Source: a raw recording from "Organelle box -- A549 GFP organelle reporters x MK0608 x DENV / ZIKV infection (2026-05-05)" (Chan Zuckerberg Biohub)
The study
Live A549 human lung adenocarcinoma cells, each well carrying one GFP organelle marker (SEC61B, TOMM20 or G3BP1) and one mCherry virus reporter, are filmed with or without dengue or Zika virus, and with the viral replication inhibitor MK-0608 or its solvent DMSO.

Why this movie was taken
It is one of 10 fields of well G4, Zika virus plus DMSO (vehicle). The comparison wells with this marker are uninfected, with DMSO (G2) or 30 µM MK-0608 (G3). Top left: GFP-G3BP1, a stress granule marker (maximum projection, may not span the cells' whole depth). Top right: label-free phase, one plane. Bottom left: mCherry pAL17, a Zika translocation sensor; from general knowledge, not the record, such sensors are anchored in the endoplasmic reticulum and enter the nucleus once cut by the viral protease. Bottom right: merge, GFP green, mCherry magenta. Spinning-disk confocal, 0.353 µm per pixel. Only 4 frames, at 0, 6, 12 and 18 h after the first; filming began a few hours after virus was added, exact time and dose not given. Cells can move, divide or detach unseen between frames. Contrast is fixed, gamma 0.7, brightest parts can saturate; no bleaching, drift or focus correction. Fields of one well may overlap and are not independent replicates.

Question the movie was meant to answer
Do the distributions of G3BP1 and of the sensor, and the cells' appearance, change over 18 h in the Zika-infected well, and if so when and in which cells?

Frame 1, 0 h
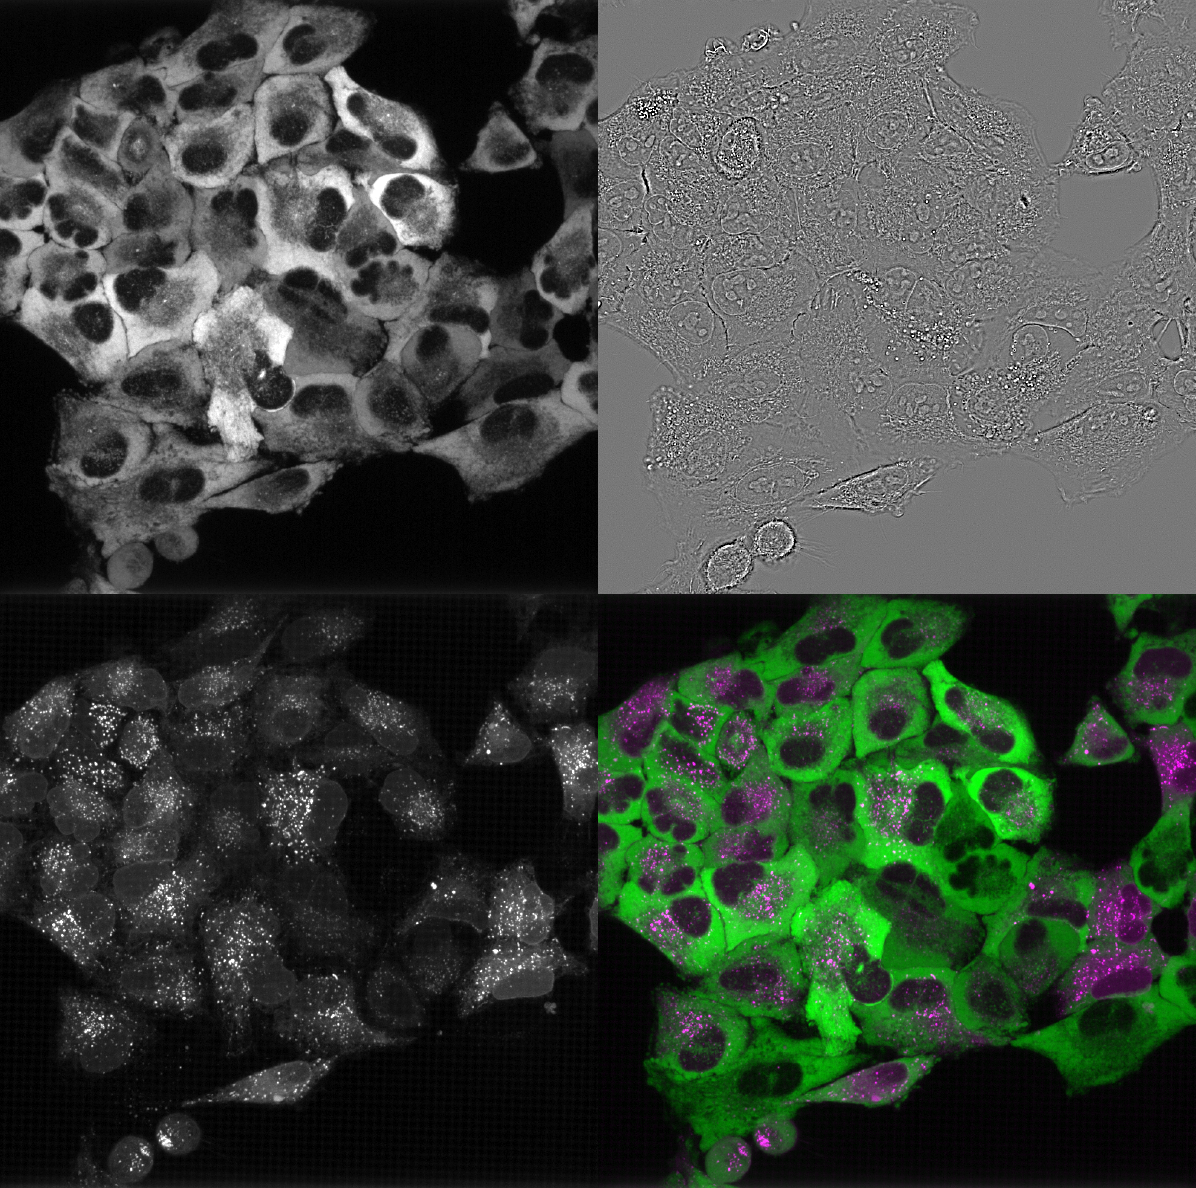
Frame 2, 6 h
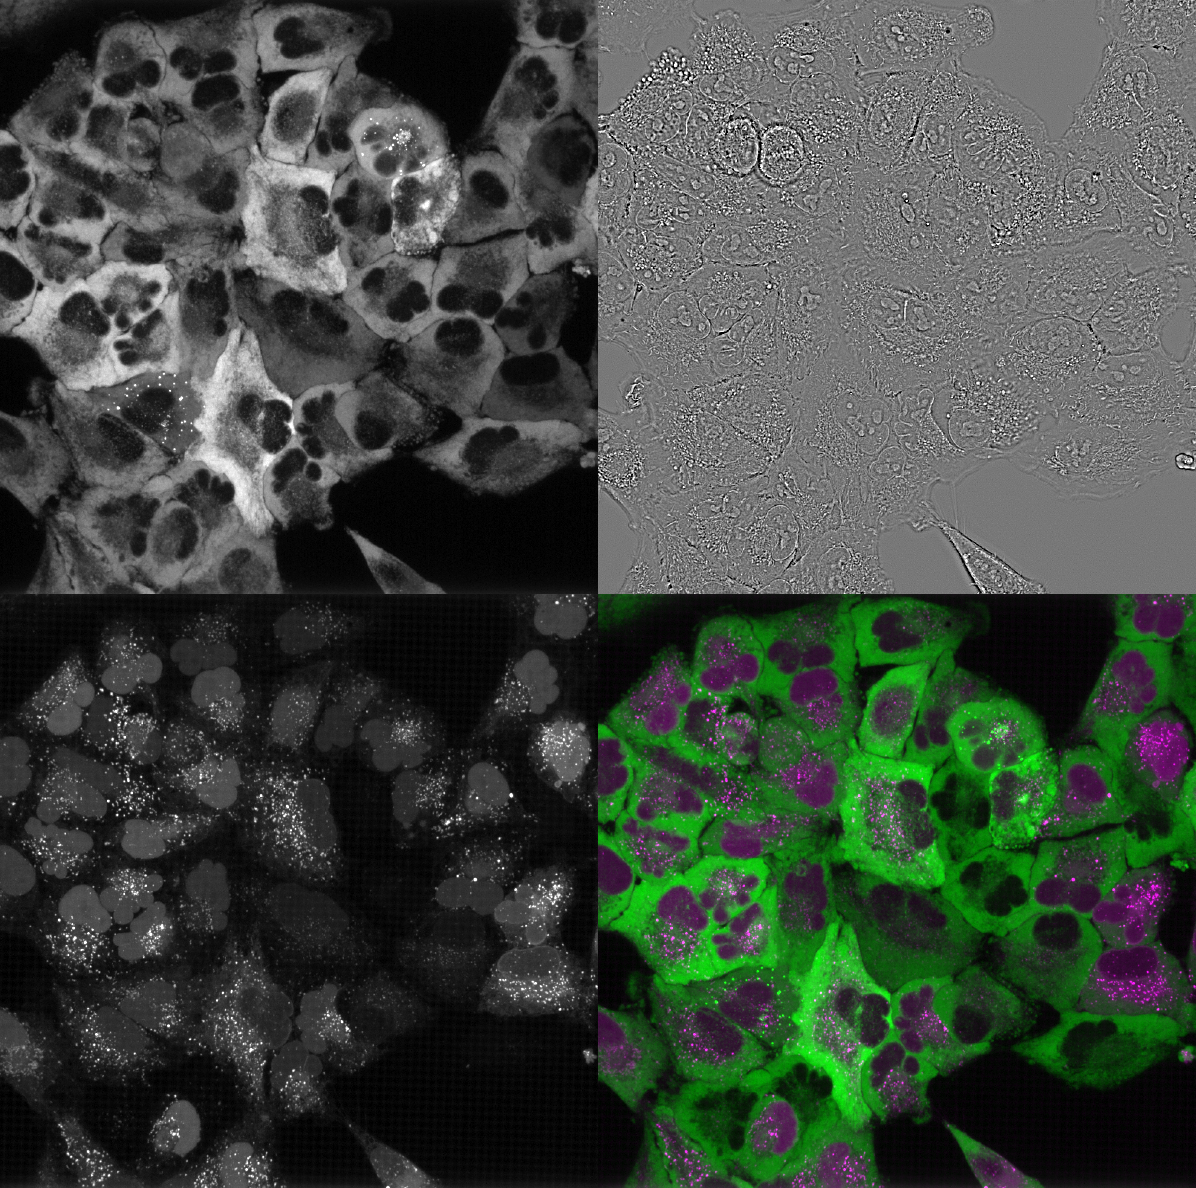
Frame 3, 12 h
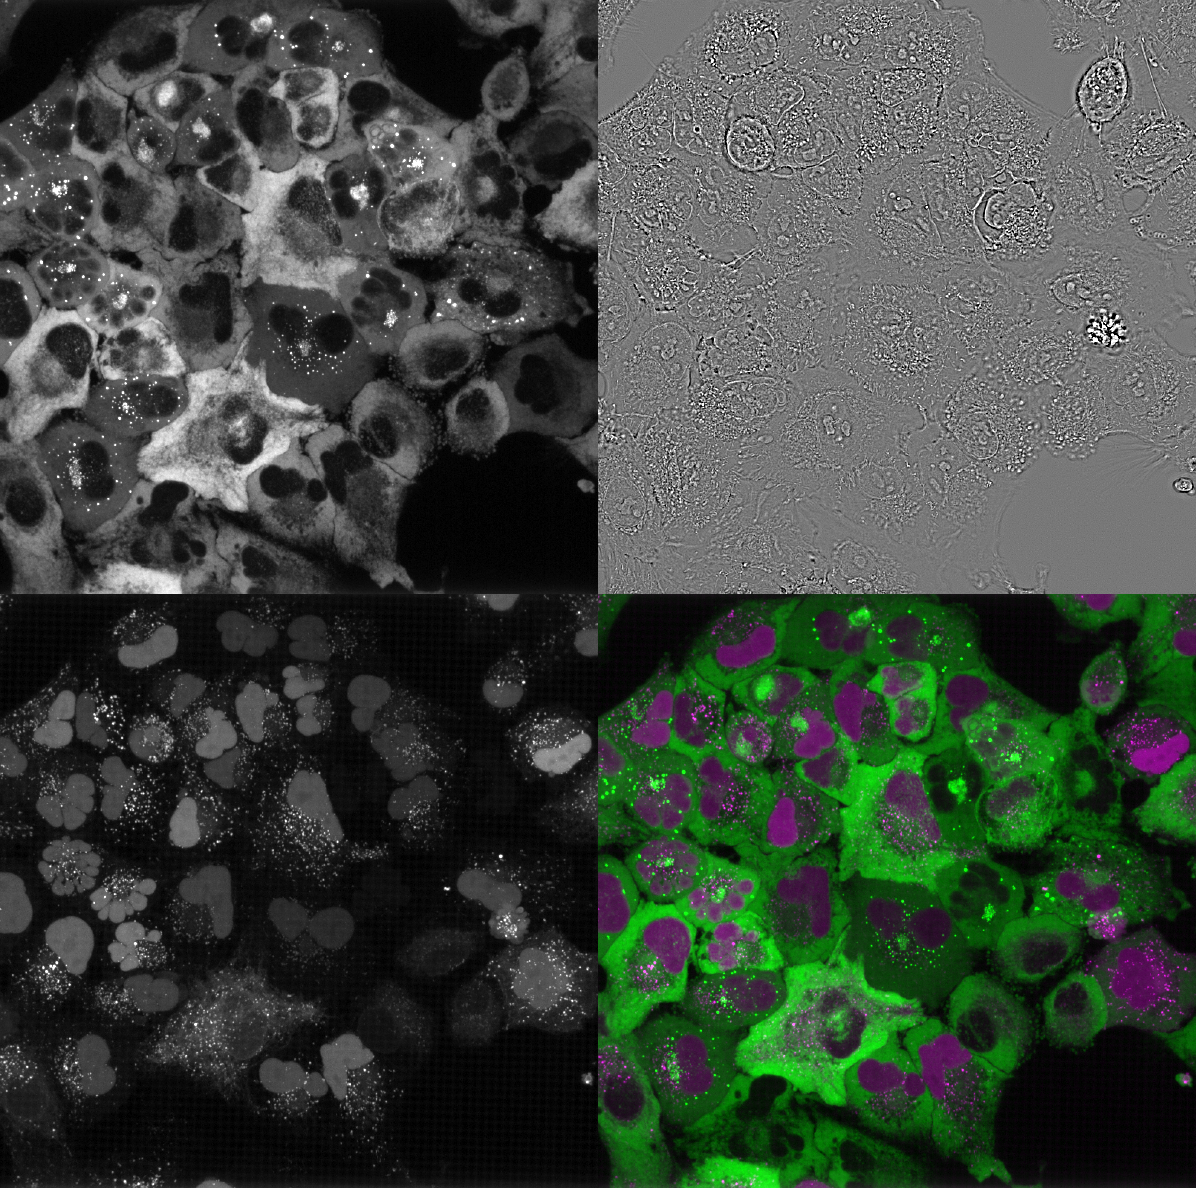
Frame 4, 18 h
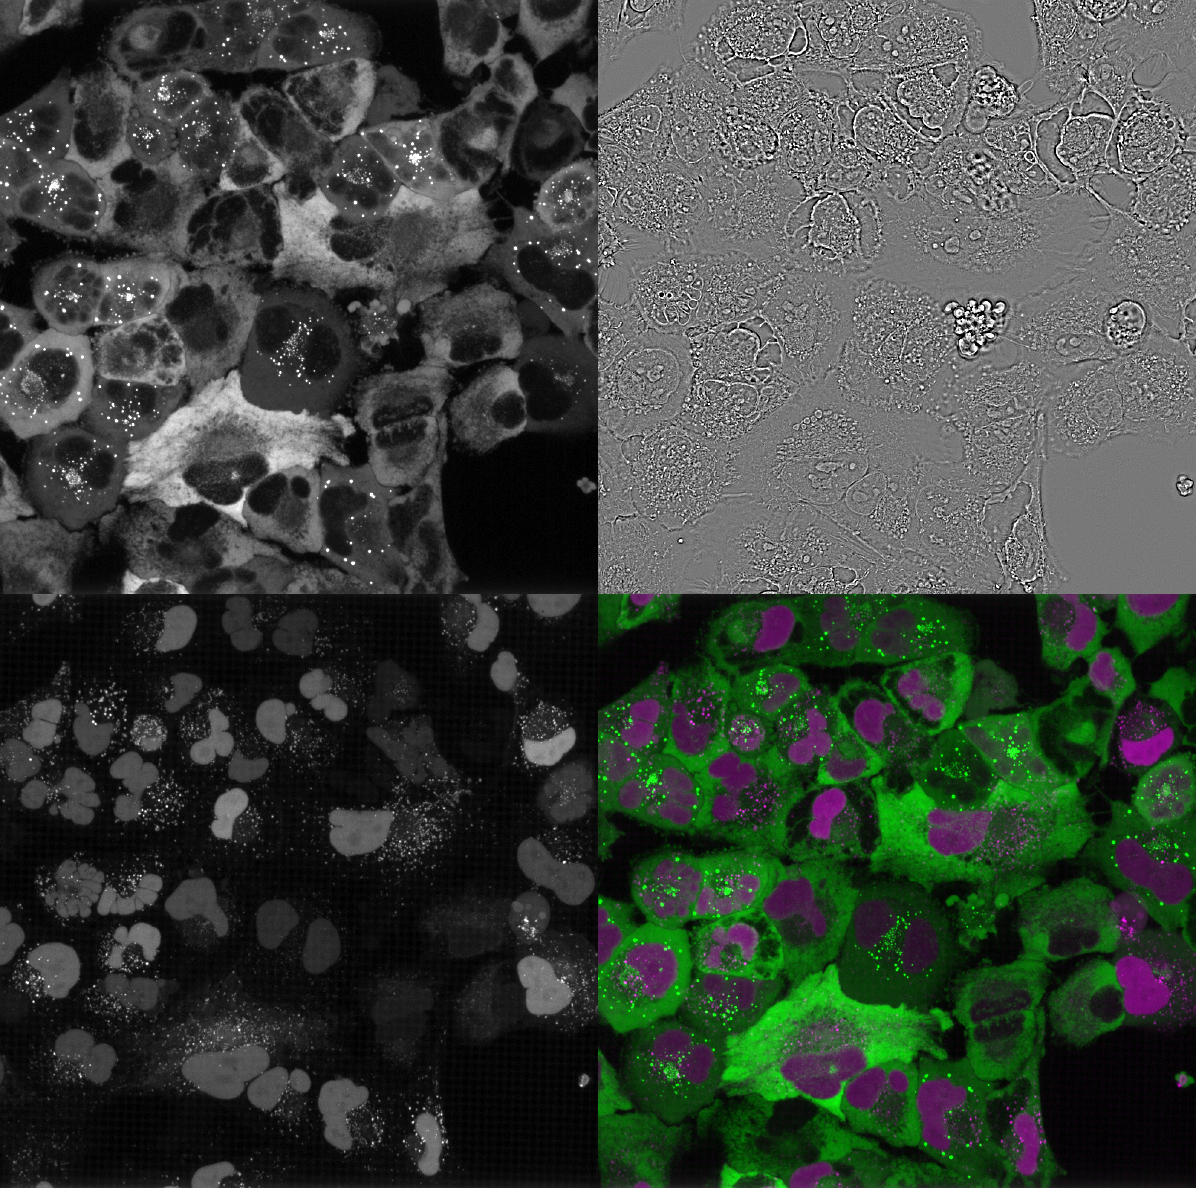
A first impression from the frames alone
Granules form mainly in dim or moderate G3BP1 cells, while the strongest expressers stay diffuse despite nuclear mCherry. Frames: at 12 and 18 h most cells with discrete granules have a dim or mid-level cytoplasm. The two brightest spread cells stay diffuse, although both have a filled nucleus by 18 h. Established: G3BP1 condenses above a threshold with RNA, and overexpression usually promotes granules, so the reverse is unexpected. Inference: excess GFP-G3BP1 may outnumber its untranslated mRNA partner, strong expressers may carry less virus, or the virus may suppress condensation there. Dimming could also be a consequence, if G3BP1 moves into granules or translation arrest cuts GFP synthesis. In the lower-left first responder the cytoplasm is already dim at 6 h, when its granules are small, so depletion alone seems insufficient there. Bright cytoplasm could also hide small granules.

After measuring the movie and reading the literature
Dim cytoplasm does not predict later granules
In Zika-infected lung cells the cells with G3BP1 granules look dimmer than their neighbours, but in 64 cells followed across four fields of one well brightness at 6 h did not detectably predict granules at 12 h, and most granule cells (25 of 36) lost diffuse signal in between.

Missing tests first. Cells were picked by eye with granule status known; 0 h tracking was unreliable, so 6 h is the baseline; frames 6 h apart cannot order dimming and granules; there is one infected well. Cause is untested.

Seen. GFP-G3BP1 forms bright round granules in a few cells at 6 h and many at 12-18 h, while two very bright spread cells stay without discrete granules although their nuclei hold sensor by 18 h. Granules go with infection: 8.5-14.4 spots per 10^4 cell pixels at 12-18 h in four infected fields, 0.2-0.9 in two uninfected.

Does level decide? Among 64 cells tracked from 6 to 12 h, granule cells are dimmer at 12 h (0.30 vs 0.47, p=0.006) but not detectably at 6 h (0.46 vs 0.50, AUC 0.44, p=0.43). Cells above 0.5 formed granules in 15 of 29 cases, the rest in 21 of 35. With strongly filled nuclei the AUC is 0.51. By the reader's own criterion the rule fails at this resolution. Against me, the main field leans the reader's way (AUC 0.26, p=0.09), only 8 of 18 cells above 0.6 formed granules, and the pooled interval, 0.30-0.60, allows a modest effect.

What changes? Between 6 and 12 h, 25 of 36 granule cells but 7 of 28 others fell below 0.8 of their level (field-stratified p=0.014; cleaned p=0.001). The main field shows this weakly (4/9 vs 2/9). Diffuse cells also dim from 12 to 18 h, five of five measured, including the two exemplars, so dimming is not unique to granule cells. Granules hold about 13-27% of local signal, so partition may be part of the loss; synthesis and shape are untested.

Image processing. The maximum projection and reduced size can hide small granules in textured bright cytoplasm and make flattened cells look dim; this could contribute to the contrast, and z-stacks are needed to exclude it. Gamma was undone. Saturation touches 0.03-0.24% of pixels in the main movie, but blunts the brightest values. Projection cannot easily explain large granules visible in other bright cells.

Literature. Partial granule formation in Zika-infected A549 is known: 10% of infected cells at 24 h (PMC10830107). RNase L-dependent bodies are a possible identity for the puncta (PMC7008361). What remains new is only a weak per-cell null on prior reporter level.

Judgement: the picture is real in this field; the inverse-expression rule is not supported across these four fields; the finding is mostly ordinary.

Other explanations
(1) High G3BP1 suppresses granules, about 12%. For: main AUC 0.26 (p=0.09), other3 0.34, only 8/18 above 0.6 with granules. Against: 15/29 above 0.5 vs 21/35 below, other4 0.71. Needs arsenite or graded expression; not available. 
(2) Strong expressers less or later infected, about 12% as general cause. For: star nuclear mCherry 0.06, 0.09, 0.19 at 6, 12, 18 h, so 'despite nuclear mCherry' holds there mainly at 18 h. Against: nuclear mCherry does not separate groups (0.127 vs 0.102, p=0.80), though it is a poor load measure. 
(3) Small granules hidden in bright cytoplasm, about 6%. Large ones are visible in bright cells by the same filter; tiny ones cannot be excluded as texture raises the floor. 
(4) Well-wide dimming/bleaching or shape, about 10% as main cause of the contrast. Uninfected 97th percentile also falls (0.77 to 0.63; 0.66 to 0.49), and diffuse cells dim from 12 to 18 h; it does not explain the 6-12 h split within fields unless granule cells flatten more. 
(5) Puncta are RNase L-dependent bodies, not stress granules: an identity question, untestable here (PMC7008361, PMC10830107).

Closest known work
Nearest, passages read: PMC10830107: A549, 24 h ZIKV, 10% of infected cells with stress granules, nearly all with p-eIF2alpha; WT A549 given dsRNA make RNase L bodies. Same: only some infected cells condense G3BP1. Differs: fixed cells; no prior G3BP1 level per cell in passages read. 
Passages read: PMC6613768, Huh7, 1-25% of ZIKV-infected cells with granules by marker. PMC7008361, small spherical RNase L bodies. PMC8177694, RNase L response heterogeneous between cells. 
Not opened: PMC10824102, PMC13036192, G3BP1 promotes granules; the latter says overexpression alone can. 
Left as new: only a per-cell live null on prior reporter level, from one well; no hit reported it.

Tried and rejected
First-pass points on gaps were corrected and viewed, then 7 dropped; jittering leaves the result. My earlier count of 13/29 bright cells with granules was wrong; it is 15/29. My earlier description of the sister pair as equally bright was wrong (0.69 vs 0.55), so it is no evidence for divergence at equal level. Low-threshold spot counts catch texture (12 in the diffuse star cell) and were not used to call granules. 0 h points for named cells fell off-cell (BL 0.08). 18 h points for c18, other3 r, other3 o and B3 fell off usable cytoplasm and are not used.

